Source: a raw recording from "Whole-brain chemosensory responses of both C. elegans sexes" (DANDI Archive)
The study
The authors image calcium in neurons of the head and tail of adult C. elegans hermaphrodites and males, and ask how chemosensory responses across the brain compare between the sexes. Food, pheromone, odour, salt, osmotic and toxic cues are flowed past the nose in random order, each for 15 s followed by 45 s of buffer.

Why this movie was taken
It is one recording of many in that collection, not chosen for what it shows. One adult male (NeuroPAL strain with GCaMP6s in all neuronal nuclei) is held folded in a U-shaped microfluidic trap. Left panel: whole field, head on the left (nose up), tail on the right, mid-body out of view; green is GCaMP6s (brighter means more calcium), magenta a calcium-insensitive red marker of neuronal nuclei. Small specks along the body can be gut autofluorescence. Right panel: the same head enlarged 2x, GCaMP6s alone in gray. The clip runs 0 to 59.77 s, 160 frames about 0.38 s apart. 450 mM NaCl is delivered from 15.4 to 30.5 s, its first presentation in the recording, with buffer before and after. Each frame is a maximum projection of 23 smoothed spinning-disk planes, so nuclei at different depths can overlap. Pixels are 0.4 µm in the left panel. Contrast is fixed; motion and bleaching are not corrected. Individual neurons are not labelled.

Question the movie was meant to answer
Does GCaMP6s signal in head or tail neuronal nuclei change around the high-salt delivery and, if so, where and when?

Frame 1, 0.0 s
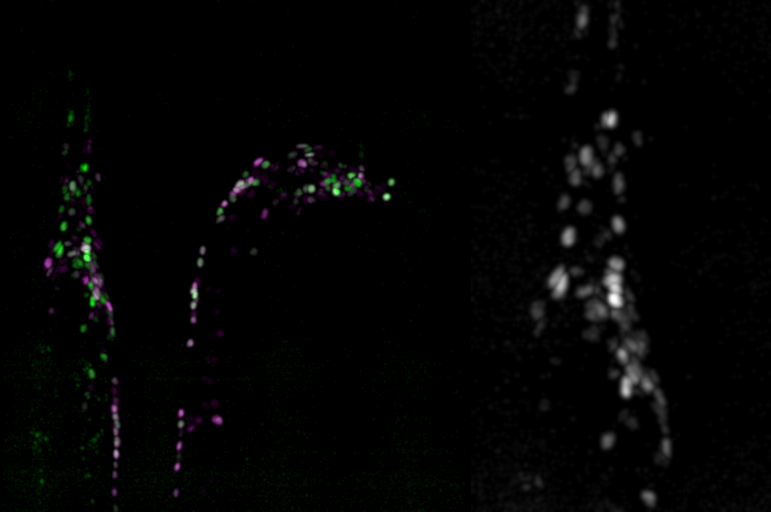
This is a male's nervous system seen through its neuronal nuclei. In the head, they cluster in ganglia around the pharynx and nerve ring, then narrow into a single file that is probably the ventral cord. The tail is densely packed, as expected for a male, whose preanal, lumbar and cloacal ganglia hold many sex-specific mating neurons.

Normally, amphid neurons with endings at the nose detect chemicals and signal through interneurons to motor circuits. From other work, ASEL responds to rising NaCl and ASER to falling NaCl, while ASH responds to high osmotic strength. A 450 mM pulse is both a salt and an osmotic challenge, so it could engage attractive and aversive pathways, at onset and at removal. Since the stimulus passes the nose, any tail response would probably be relayed through the nervous system.

For now the worm is in buffer. GCaMP6s is already uneven: a tight column of head nuclei and a few near the tail tip are brightest, while neighbours are dim. Resting calcium, reporter expression and overlap in depth could all contribute, so one frame cannot identify active cells. Nuclear GCaMP6s also smooths fast signals, so this is the baseline for judging later changes.

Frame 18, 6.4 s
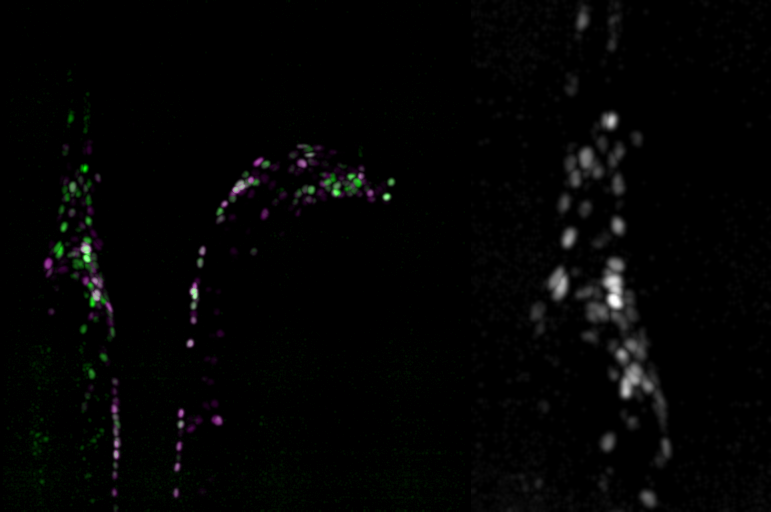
The male's motor circuit changes state at about 4 s, while only buffer flows. The nucleus directly in front of the brightest one in the head column gains GCaMP6s signal by about 30% between 3.4 and 6.4 s. A nucleus in the ganglion where the cord begins and several cord nuclei toward the tail rise with it, some by about 60%. Other nuclei fall over the same seconds, including some in both parts of the cord and one in the tail ganglia. The bright pair holds steady.

Opposite changes among neighbours, at matching times in head and tail, cannot come from one depth shift or from bleaching. The signal supplied as the calcium-insensitive marker changes in the same nuclei and directions, often more steeply. It is therefore no fixed reference here. It probably carries calcium too, through leakage between channels or exchanged labels.

In other work, AVA drives A-class motor neurons for reversal, B-class neurons serve forward movement, and the two sets inhibit each other (PMC5780044). The rising and falling sets may be these, though no cell is identified. With no stimulus yet, the switch is spontaneous. A later switch near the salt pulse would not automatically be salt-evoked.

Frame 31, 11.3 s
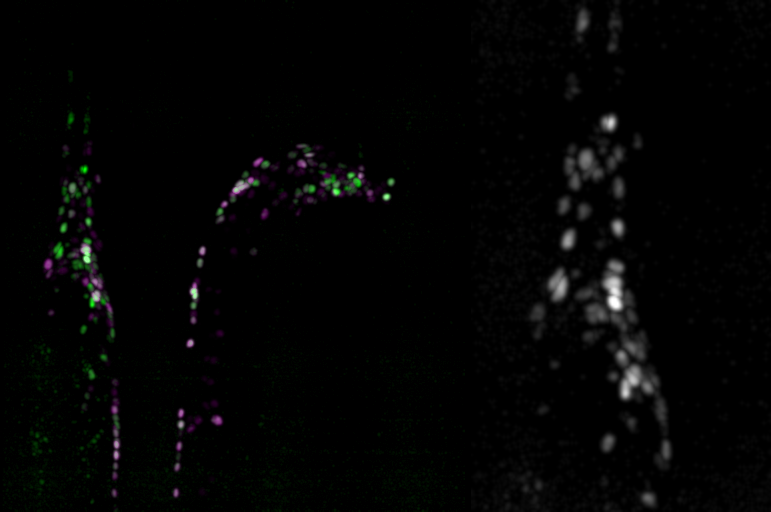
The male's motor circuit settles into the state it entered at about 4 s. The head nucleus in front of the brightest one and its partners in the cord hold a high GCaMP6s plateau, while the opposing set keeps falling until about 11 s. The joint plateau in head and cord supports a lasting command state over a brief burst.

More neurons join late. From about 6 s, a few dimmer nuclei ahead of the nerve ring, including the one anterior to the bright pair and the one across from it, rise in the signal supplied as the red marker. Their GCaMP6s signal barely moves. This again suggests that the so-called marker reports calcium, perhaps better than the labelled GCaMP6s signal does. The bright pair stays constant in both.

The head also slides tailward, by about 0.3 µm near the nose between 6 and 11 s, while the tail hardly moves. Slow muscle shortening in this state could cause that, although slippage in the trap is possible. Salt is due in about 4 s, so any response will arrive on top of an already active motor state.

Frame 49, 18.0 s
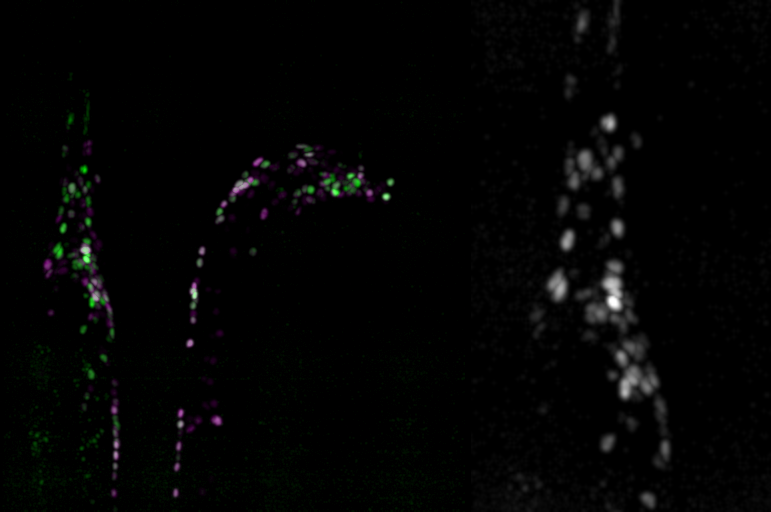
Salt reaches the male's nose, and two head neurons answer within about 1 to 2 s. Just behind the bright column, toward the ventral cord, a nucleus that had been flat begins to rise at about 16.6 s and nearly triples by 18.0 s. A small nucleus near the front of the head also roughly triples. Both rises appear in the signal supplied as the red marker, while the labelled GCaMP6s signal hardly changes. Since a nucleus beside them can fall in that same signal, calcium explains it better than depth.

An early, sharp onset fits sensory neurons or their first partners. ASEL answers rising salt, and ASH answers osmotic shock (PMC8429449), but position alone does not identify these cells.

Other cells fall. The frontmost of the two dim nuclei behind the bright pair, the nucleus across from the one ahead of the pair and several cord nuclei begin dropping at 16 to 17 s. The high motor set also starts to decline at about this time. Inhibition by salt would fit, but this circuit had already switched once in buffer.

The flow change pushes the head sideways by a fraction of a micrometre, too little to create such a rise.

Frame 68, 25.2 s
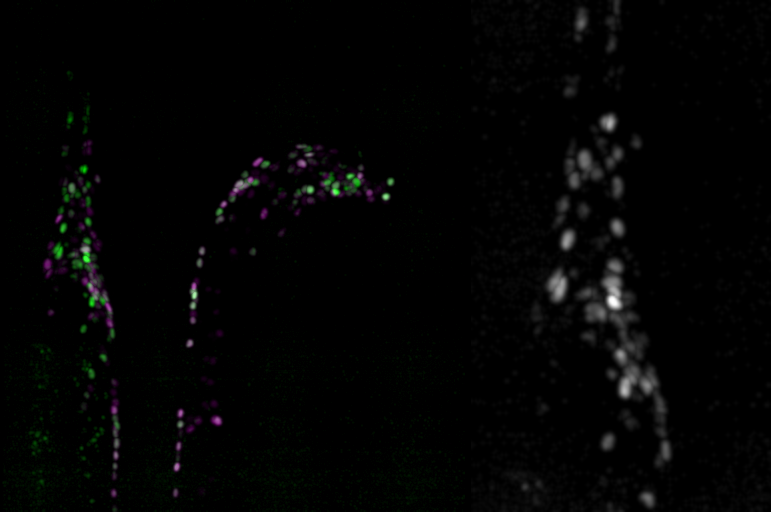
The male's salt-responding neurons are near their peak while the motor circuit leaves its earlier state. The nucleus just behind the bright column reaches about four and a half times its baseline near 22 s, in the signal supplied as the red marker, and is only slightly lower at 25.2 s. The small nucleus near the front of the head peaks near 20 s and sags sooner. Sustained and adapting responses to one stimulus would fit these two shapes.

The head nucleus in front of the brightest one loses about a third of its GCaMP6s signal between 18.0 and 25.2 s. Its partners in the ventral cord fall with it. The opposing set now climbs, including one nucleus in the tail ganglia, two in the head and one in the cord. This is the reverse of the earlier switch. It begins within 1 to 2 s of salt, so the stimulus may have ended that state, but spontaneous timing remains possible.

The frontmost dim nucleus behind the bright pair has stopped falling and stays low, while its neighbour is steady. A loss in one cell beside an unchanged one fits inhibition or lost tonic input better than bleaching.

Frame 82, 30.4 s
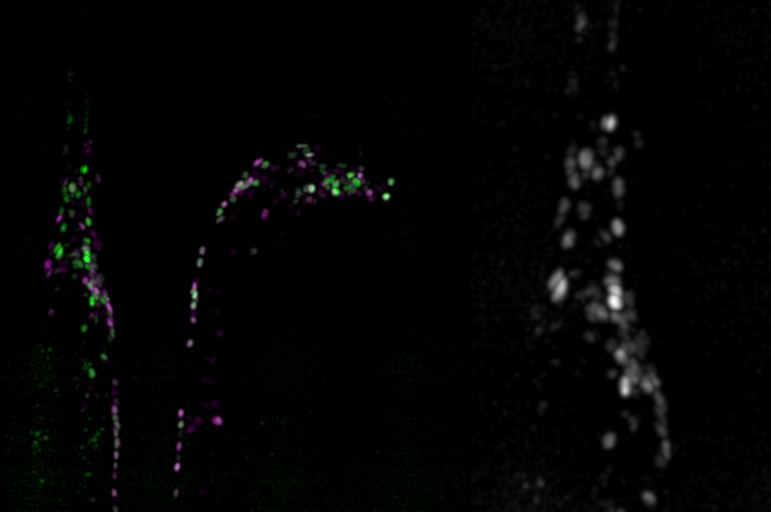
The male's motor circuit completes its swing late in the salt pulse. The head nucleus in front of the brightest one and its cord partners continue to lose GCaMP6s signal, while the opposing set keeps rising, most clearly in one tail-ganglion nucleus. The salt-responding nucleus behind the bright column declines slowly but stays more than three times above baseline, so that cell adapts only partly while salt is present.

A separate neuron fires in the tail. An isolated nucleus just ahead of the tail ganglia, on the side away from the cord, jumps from near darkness at 25.2 s to a peak by 25.9 s, then decays over about 3 s. The steep rise and smooth decay look like one calcium transient. The nearby tissue moves by less than 0.1 µm, far too little to bring a hidden nucleus into view. Coming 10 s after onset, it has no clear link to salt.

The nucleus just anterior to the bright pair dims in both signals at 30.4 s, just as the flow switches and the head shifts sideways. That makes movement during the scan likelier than falling calcium.

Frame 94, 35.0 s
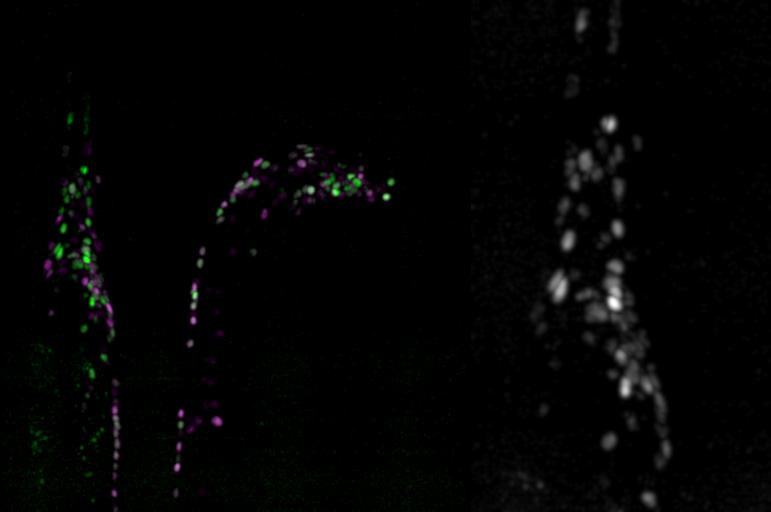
Salt leaves, and the male's salt-responding neurons switch off. The nucleus just behind the bright column, which had sagged only slowly in salt, falls faster from about 31 s and loses nearly half its signal by 35.0 s. The small nucleus near the front of the head falls back almost to its pre-salt level. Both rose after onset and fell after removal, so they are the best salt-driven cells here. Their slow decline is partly how long calcium and the indicator take to clear.

One cord nucleus toward the tail starts to brighten at about 33 s, in both GCaMP6s and the signal supplied as the red marker. It could be a delayed off-response or a late recruit to the current motor state. It lies far from the nose, so a relayed signal is more plausible than direct sensing.

The nucleus just anterior to the bright pair is back by 31.2 s. Its loss lasted under a second in both signals, so it does not mark inhibition lifting. The head nucleus in front of the brightest one and its cord partners remain low and the opposing set remains high, so salt removal does not reverse the motor state.

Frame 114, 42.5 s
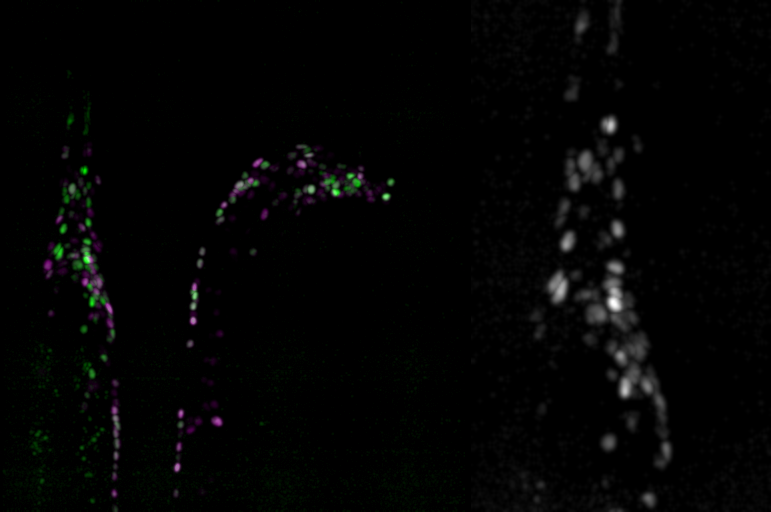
The male's motor circuit stays in the state it reached during salt. The head nucleus in front of the brightest one sinks slightly further, its partners in the ventral cord stay low, and the opposing nuclei remain high in head, cord and tail ganglia. The cord nucleus that began to brighten at about 33 s reaches its peak near 37 s and then holds much of it, which fits joining this state better than a brief off-response.

The salt-responding nucleus behind the bright column continues toward its baseline, so salt activity is ending on schedule with the stimulus rather than lasting through buffer.

Other head cells follow their own course. The brightest nucleus in the column, almost constant in GCaMP6s, nearly triples in the signal supplied as the red marker between 35 and 42 s. Since its neighbour in front does not rise, this is probably a change in that cell's calcium. A nucleus further back, on the ventral side, starts rising after 40 s. These begin too long after salt removal to be called off-responses, and spontaneous activity is the simpler reading.

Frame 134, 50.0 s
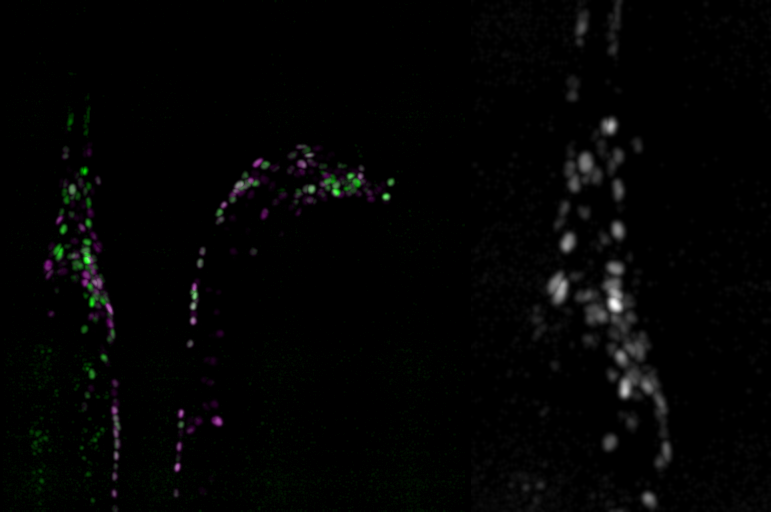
The male's motor circuit remains in the same state until the end of this stretch. The head nucleus in front of the brightest one and its cord partners are at their lowest GCaMP6s level, and most of the opposing set is still high. Some of that set slips a little by 50.0 s, including the tail-ganglion nucleus, while the cord nucleus that brightened after salt has lost part of its signal.

The isolated neuron ahead of the tail ganglia fires again. It is dark at 45.5 s, peaks by 46.2 s and has nearly decayed by 50 s, much like its transient at 25.9 s. Two similar events about 20 s apart, one in salt and one in buffer, suggest an intrinsic or movement-linked rhythm rather than a salt response, though two events are too few to prove a rhythm.

In the head, the ventral nucleus that began rising after 40 s roughly doubles from 42.5 to 50 s. The salt-responding nucleus is back at its pre-salt level about 20 s after removal. The two dim nuclei behind the bright pair barely change, so the frontmost has recovered only in part, and its earlier fall may not have been a simple reversible response.

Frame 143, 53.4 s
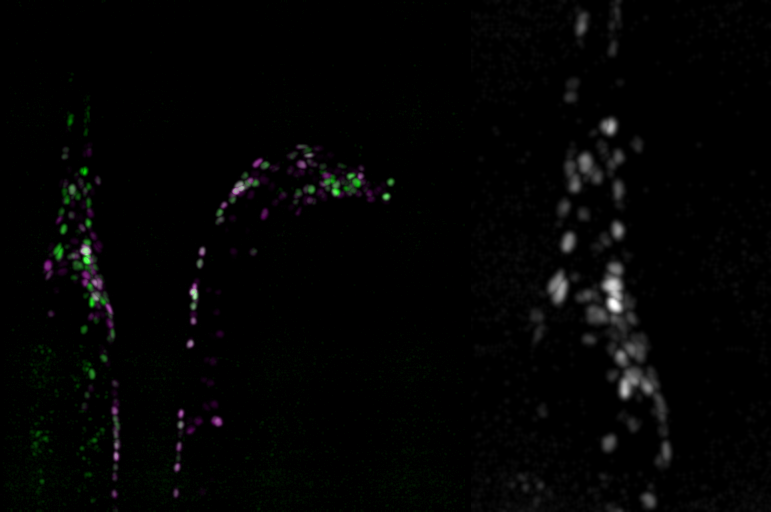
The male's motor circuit switches back to the state of the first seconds. The nucleus directly in front of the brightest one in the head column more than doubles its GCaMP6s signal between 50 and 53.4 s. Cord nuclei toward the tail nearly double within about a second of it, and a nucleus in the ganglion where the cord begins follows more slowly. The opposing set falls at the same time in head and cord, and so does the tail-ganglion nucleus. The bright pair stays steady.

A depth shift cannot raise one set and lower another along the whole body, so this is coordinated neural activity. The signal supplied as the red marker rises and falls in the same cells, as it did in the earlier switches, which is why some cord nuclei look dominated by it.

The switch comes 20 s after salt removal and resembles the one in buffer at about 4 s, so it is more probably spontaneous than an off-response. A reversal command, with the head cell perhaps AVA and the cord cells A-class motor neurons, would fit both the partnership and the opposition, but identities remain a guess.

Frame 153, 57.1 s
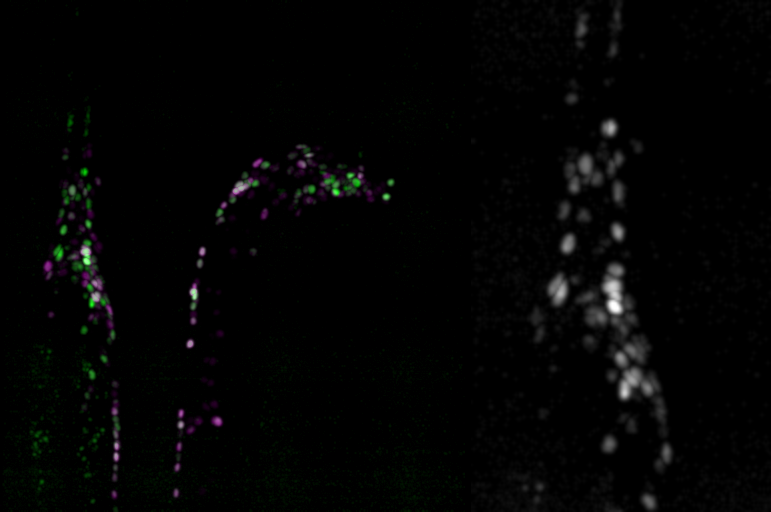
The male's circuit holds its new motor state and recruits more of it. The nucleus in front of the brightest one in the head column keeps the GCaMP6s level it reached by 53.4 s, while its partners catch up: cord nuclei toward the tail and the nucleus where the cord begins gain another 10 to 40% by 57.1 s. Cord nuclei on the head side rise too. The opposing set continues to fall, including the tail-ganglion nucleus. Head first and some cord cells later would fit a command neuron driving slower followers, although the followers could simply accumulate calcium more slowly.

The brightest head nucleus also roughly doubles in the signal supplied as the red marker, while its labelled GCaMP6s signal increases only slightly. It joined the first such state in the same way.

The head slides tailward faster now, about 0.3 µm near the nose in under 4 s, and less behind the nerve ring. Muscle shortening driven by this state could cause it, as the head also moved during the first episode, but slippage in the trap is not excluded.

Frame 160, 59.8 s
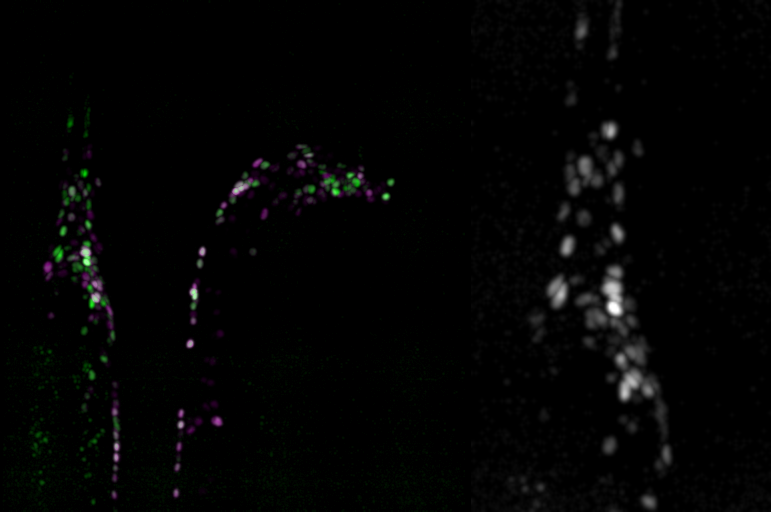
The male ends the clip still in the motor state that returned near 50 s. The head nucleus in front of the brightest one stays at its high GCaMP6s plateau, its cord partners reach or exceed their levels before salt, and the opposing nuclei in head, cord and tail ganglia sink to their lowest. The frontmost head nuclei move about 0.4 µm further tailward while the tail stays put.

Across the minute, three coordinated switches dominate: near 4 s, from about 16 s, and near 50 s. The first and last had no stimulus. The middle one began within 1 to 2 s of salt and may have been triggered by it, but one trial cannot show that.

Salt responses stand out in two head nuclei that rose within 2 s of delivery and fell after removal. They appear almost only in the signal supplied as the red marker, which has behaved like calcium throughout. The brief dimming ahead of the bright pair at 30.4 s was probably movement. Repeated pulses and NeuroPAL identities could name the responders and tell evoked from spontaneous switching.

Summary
This male's head ganglia and ventral cord form a circuit in which nose neurons report salt to interneurons that set motor state. Two opposing sets of neurons dominate the minute. About 17 nuclei in the head and along the cord, including the one directly in front of the brightest in the head column, switch on near 4 s, decline from about 16 s, stay low until 50 s, then switch on again. About 13 others in the head, cord and tail ganglia do roughly the opposite. Opposite signs, at matching times along the body, rule out a depth shift.

Salt, from 15.4 to 30.5 s, evoked clear rises in at least two head nuclei. One behind the bright column rose about 4.5-fold by 22 s and declined after removal. A small one near the front of the head followed the same pattern.

One caution affects every reading. The signal supplied as the calcium-insensitive marker carries these responses, while the labelled GCaMP6s signal shows them weakly (roughly 7% of the size in raw units, on a fixed offset that differs between cells). The same happens in three other recordings. The two channels are probably exchanged with some leakage, which the raw data should settle.

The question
Yes, if the supplied marker signal is read as calcium. Two head nuclei rise within about 1 to 2 s of salt from flat baselines and decline faster after it leaves. One dim head nucleus behind the bright pair and several cord nuclei fall at onset. Two other males given the same pulse each show prompt rises in head nuclei; a hermaphrodite given only buffer shows none from a steady baseline, though it does switch state, starting before the flow change. In labelled GCaMP6s alone, the clear changes are the motor-state switches.

The switch that starts at about 16 s affects head, cord and one tail-ganglion nucleus. Salt may have triggered it, but similar switches near 4 s and 50 s had no stimulus. The two bright tail-tip nuclei only fade slowly, with no salt timing. The nucleus anterior to the bright pair dipped in both signals for a single frame at 30.4 s, when the flow change moved the head, so it is not a response. Overlap, unidentified cells and a single trial limit all of this.

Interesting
1. The opposing sets could be reversal and forward commands. In other work AVA drives A-class motor neurons, B-class neurons serve forward movement, and the two sets inhibit each other (PMC5780044). I am confident of the opposition, less of the names. NeuroPAL identities would test it.

2. An isolated neuron just ahead of the tail ganglia fires two sharp transients, peaking at 25.9 and 46.2 s. Each rises in under a second and decays over a few seconds. One falls in salt and one in buffer, so a rhythm or movement link is likelier than salt. The whole recording would show whether the 20 s interval repeats.

3. The head slides tailward by about 2 µm near the nose, 1.6 µm at the nerve ring and 0.7 µm behind it, while the tail hardly moves. The slide is fastest in the first and last motor episodes, so that state may shorten head muscle. Slippage could mimic it. Muscle calcium imaging, or paralysed worms, would help.

